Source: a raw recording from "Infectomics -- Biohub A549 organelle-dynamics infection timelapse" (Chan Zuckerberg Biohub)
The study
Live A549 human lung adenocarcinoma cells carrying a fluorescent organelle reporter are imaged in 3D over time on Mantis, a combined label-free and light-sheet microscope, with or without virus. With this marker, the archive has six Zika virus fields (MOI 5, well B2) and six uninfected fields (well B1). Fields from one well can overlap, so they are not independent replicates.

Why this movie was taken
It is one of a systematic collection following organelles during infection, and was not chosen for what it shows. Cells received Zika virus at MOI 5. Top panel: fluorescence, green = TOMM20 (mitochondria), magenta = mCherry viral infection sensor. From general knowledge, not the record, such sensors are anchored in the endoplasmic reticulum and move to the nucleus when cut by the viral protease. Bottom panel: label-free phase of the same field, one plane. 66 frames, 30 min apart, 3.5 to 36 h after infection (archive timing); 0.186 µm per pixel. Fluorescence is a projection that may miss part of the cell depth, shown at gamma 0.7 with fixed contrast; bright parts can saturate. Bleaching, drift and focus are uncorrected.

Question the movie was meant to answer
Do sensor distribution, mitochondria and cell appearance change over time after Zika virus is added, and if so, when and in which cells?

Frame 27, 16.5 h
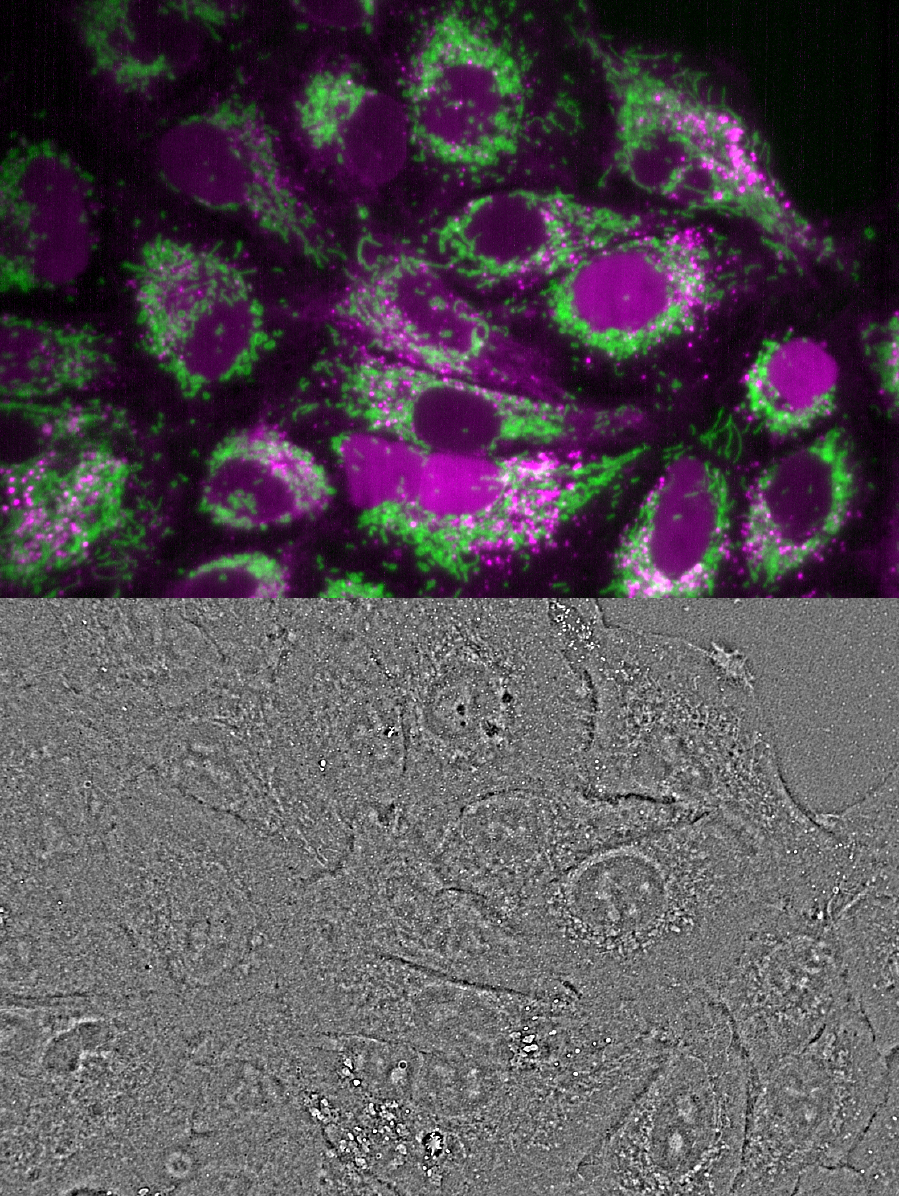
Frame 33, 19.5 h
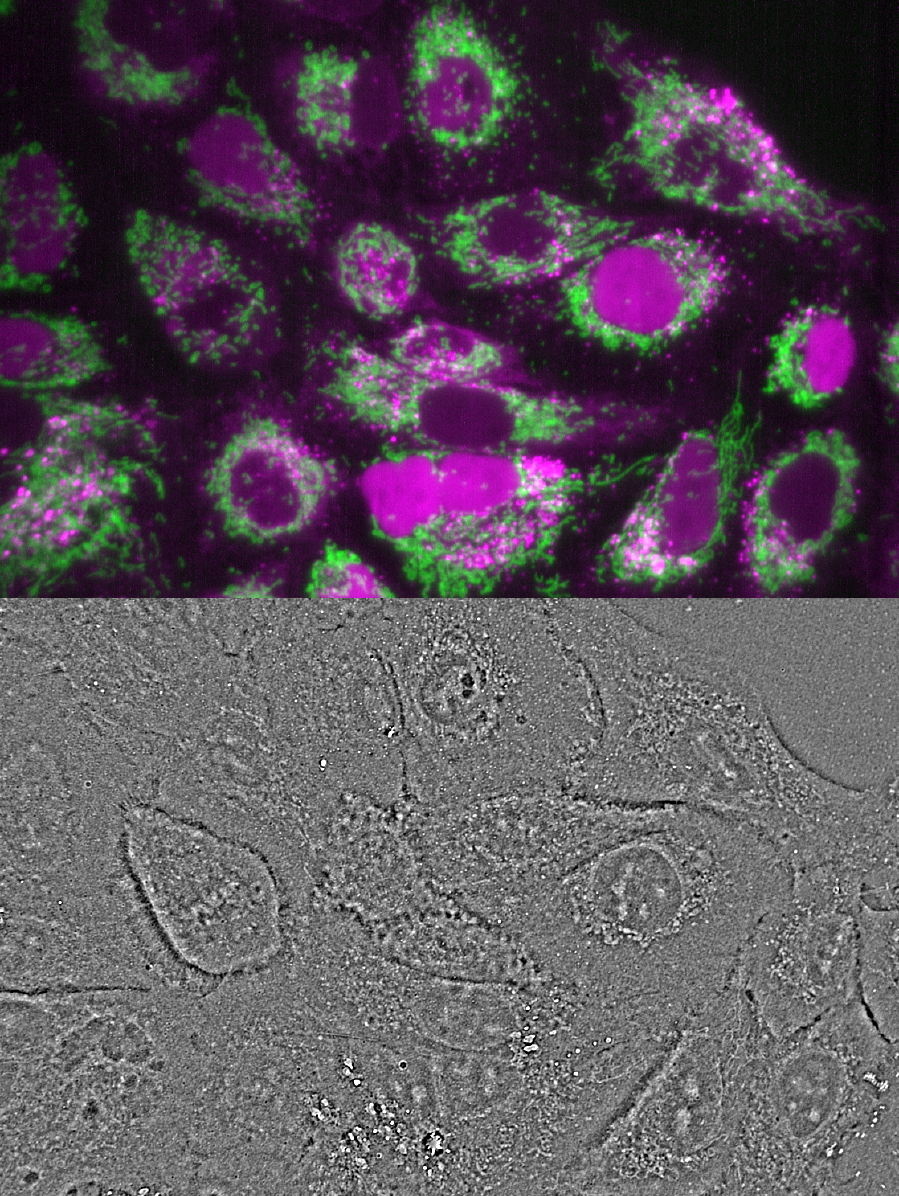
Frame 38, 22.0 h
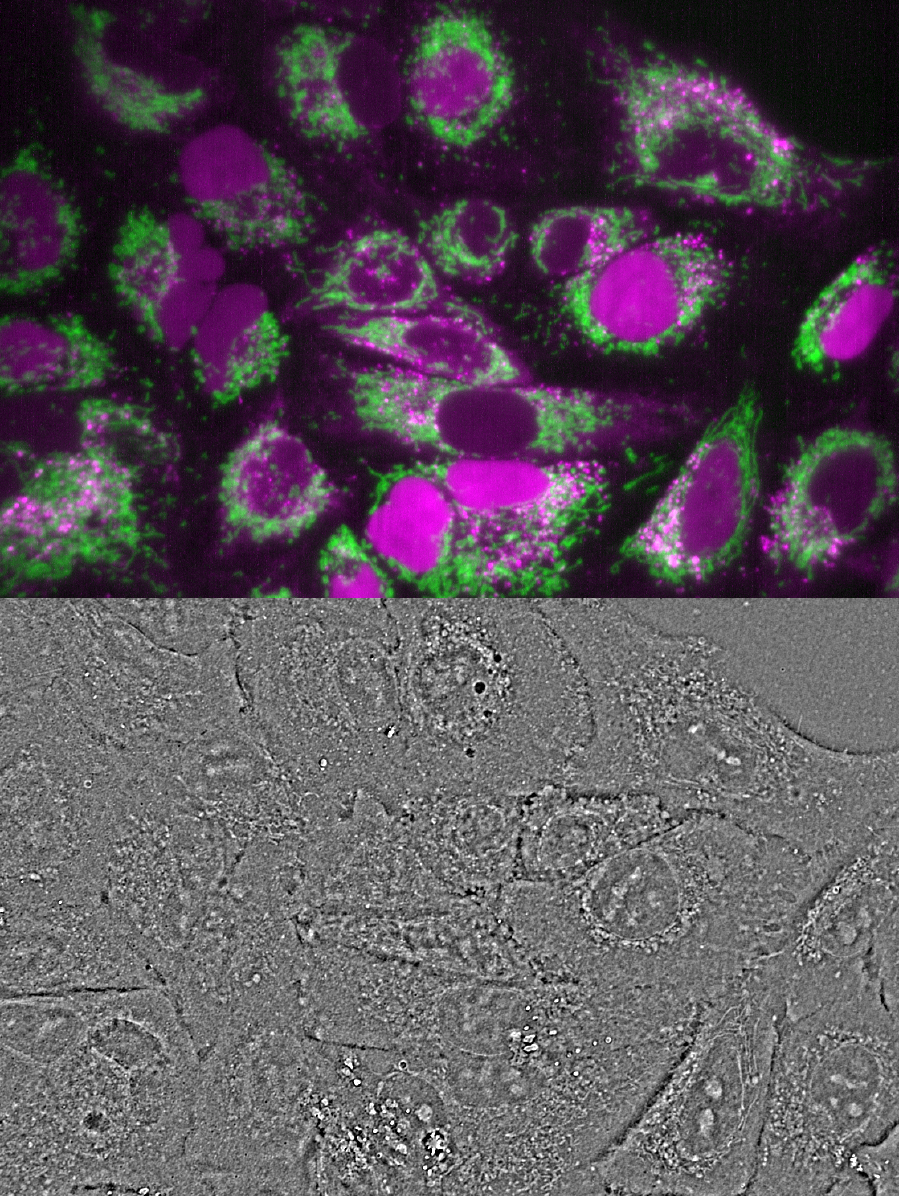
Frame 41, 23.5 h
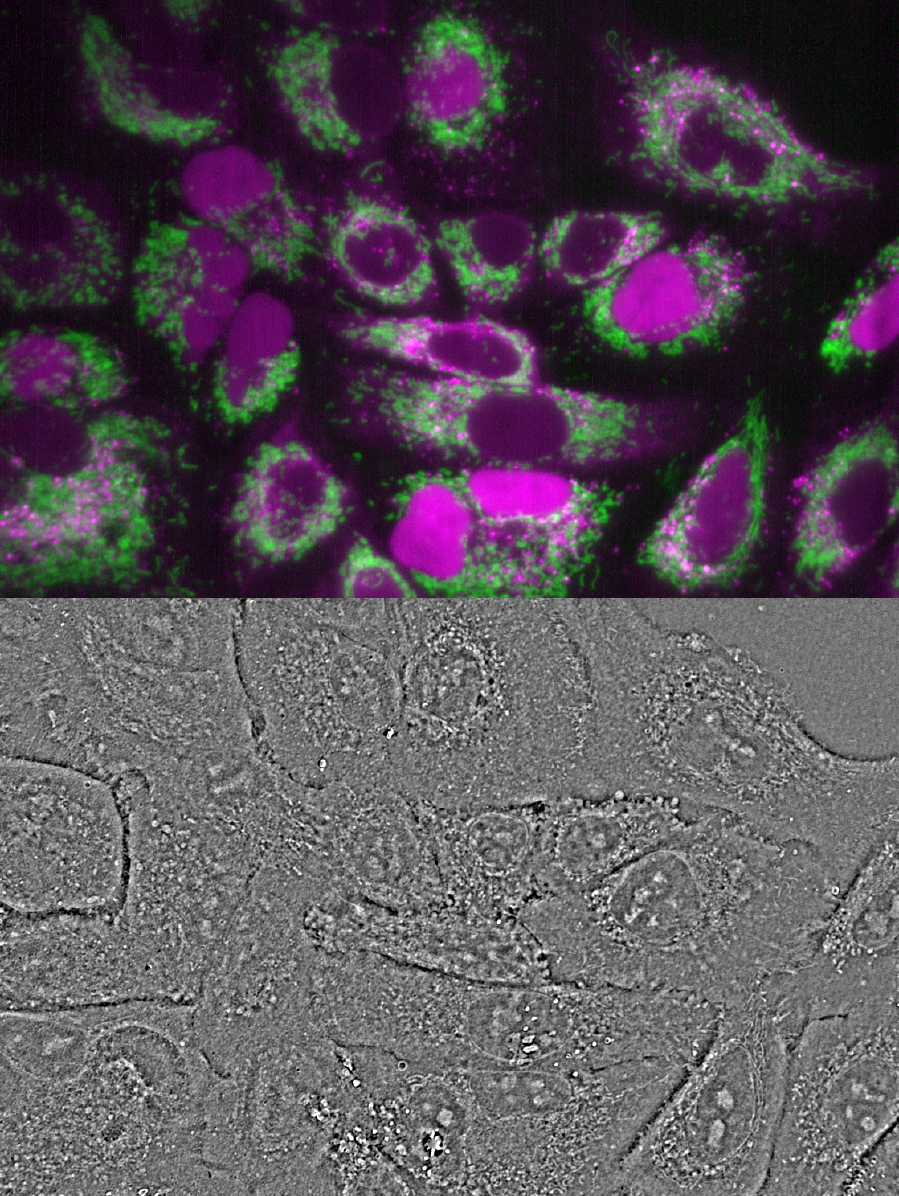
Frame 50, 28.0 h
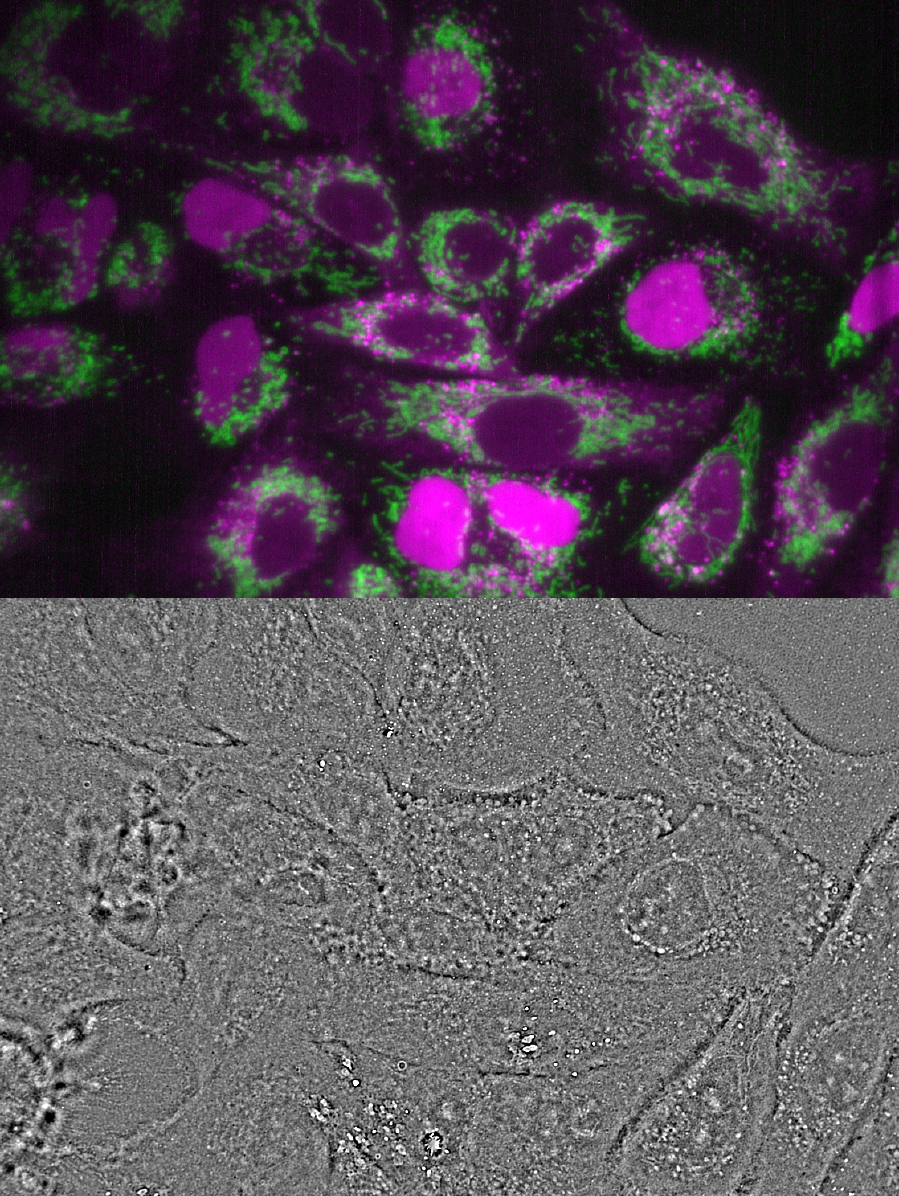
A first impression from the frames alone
At a nominal MOI of 5, most cells never show a sensor response within 36 h. Seen: strong nuclear mCherry is confined to a few cells from 16.5 h and a few more after 20 h, and most nuclei are still dim at 36 h. Established: if infectious particles distribute by Poisson statistics, MOI 5 should leave under 1% of cells uninfected. Inference: the effective MOI on A549 cells is far lower than stated (for example a titre from another cell line), or many cells took up virus but suppress or delay translation, or the sensor misses weak infection. The second option would make the dim cells an abortive or silent infection class rather than uninfected controls.

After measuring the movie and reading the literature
About half of tracked cells show the infection signal
In lung cells given Zika virus, about half of the nuclei counted at 23.5 hours (37 of 75), not just a few, had switched on the infection sensor; fewer are positive at 36 hours, partly because responding cells die and others divide, and why the rest stayed dark was not tested.

What cannot be tested comes first: no viral RNA, viral protein, titre or interferon measurement exists here, so why many cells stay dark is open.

What is seen is that the first reader's proportion is off. Cells differ widely in sensor expression, so nuclear brightness misleads. Scored as nuclear over perinuclear signal in the same cell, 37 of 75 nuclei (49%) in four Zika fields had responded at 23.5 h, against 0 of 27 in two uninfected fields. In the main movie it was 10 of 21, five of them no brighter than uninfected nuclei can be. At 36 h only 20 of 67 were positive, so 'most are dim' holds as a snapshot. Visible causes include responders that burst or shrink and dim cells that divide, plus cells crossing the field edge; their shares were not measured.

Most onsets found lie between 10 and 20.5 h, median about 15 h in 26 nuclei, but that sample was chosen by being positive at 23.5 h. Tracing the 36 h positives back, 17 of 20 were already positive by 24.5 h; one clearly turned on near 30 h, one probably did, and one entered the field already strong. My earlier statement that nothing new appears after 23.5 h was wrong.

Other results count against a tidy two-state story: nine nuclei at 36 h have intermediate ratios, and two weak responders faded below the cut-off. A few cells carry no sensor and cannot report.

The ordinary account is an effective dose below the label: under equal susceptibility, 49% equals about 0.7 productive infections per cell, where a true MOI of 5 would leave under 1% uninfected. Partial infection at high nominal dose is known: dengue at MOI 10 infects about 60% of A549 cells (PMC4697809). Interferon, which A549 cells make and which restricts Zika, may slow later spread. Unequal susceptibility or silent infection would look the same.

The nearest paper, PMC5850402, used the same kind of sensor in A549 with Zika at MOI 10 and reports a nuclear fraction that rises until 28 h, then plateaus, with death mainly in responders. Little is left as new beyond the practical point: score by ratio, track cells, and do not count only at the end.

Limits: one infected and one uninfected well, possibly overlapping fields, one unblinded observer. The projection may miss cell depth and saturate, which could blur weak responders, but controls imaged alike show none.

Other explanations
1. Silent or abortive infection in dark cells (about 10% as main cause). Not excluded: no RNA or protein stain. Against: some dark cells divide normally, which is weak evidence.

2. Unequal susceptibility between cells, such as state, receptor or basal interferon genes (about 15%). Cannot be separated from dose here.

3. Sensor misses infection (about 5%). For: sensor-null cells exist (3 nuclei seen), and two responders weakened to R about 1.5. Against: low expressers are caught by ratio; most dark cells have ER and nuclear-rim signal. The A549 sensor line in PMC5850402 agreed with envelope staining.

4. Infection still spreading or delayed at 36 h (about 5% as main cause, but a real contributor: 1 clear and 1 probable late onset of 20 positives at 36 h).

Projection, excerpting or display: the top panel may miss part of the cell depth and bright parts saturate. Out-of-plane or overlapping cytoplasm could lower R and blur weak responders, and saturation would understate the strongest. It is unlikely to create the gap at 23.5 h, as uninfected fields imaged the same way give none above 1.12. Cells crossing field edges, death and division do change the 36 h fraction.

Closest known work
PMC5850402 (opened): nearest. A549, the same type of ER-anchored NS2B-NS3-cleaved nuclear reporter (GFP), Zika at MOI 10, live imaging. The nuclear fraction rises within 28 h and then plateaus (Fig 4f,g by text; figure not viewable); cells without translocation are treated as uninfected; over 50% of responders die within 16 h, about 80% by 40 h, against under 10% of non-responders. Differs: MOI, fluorophore, and the passages read do not discuss dose mismatch or give the plateau value.

PMC4697809 (opened): dengue, A549, MOI 10 TCID50/cell, about 60% infected at 24 h; interferon protection heterogeneous. Differs: dengue.

PMC7290589 (opened): interferon restricts Zika over 100-fold in A549; stocks titred on Vero. Differs: no live single-cell data.

PMC7349056 (opened): RIG-I-dependent interferon in Zika-infected A549. Differs: no single-cell fraction in passages read.

PMC9640912 (abstract only): dengue protease reporter.

Left as new: only the fraction for this dataset and the practical point that brightness and the 36 h snapshot undercount responders.

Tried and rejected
'No new responder after 23.5 h' (first draft): tested in checks and rejected, with one clear and one probable late onset. 'A single wave': dropped, since the onset sample was conditional on being positive at 23.5 h. Absolute nuclear brightness as score: rejected, because uninfected nuclei (up to 29) overlap weak responders (16-28). First tracking script returned nothing; rerun at half resolution. Automated tracks slip at divisions, edges and crowding (examples in checks: control R above 1.5; a trace of 002000 (230,225) that fell to R 0.6 while the nucleus stayed bright by eye), so fractions rest on hand-placed points. The Fisher test in a check used 36/72, not the final 37/75, and is not relied on. Searches that gave nothing closer: checks.

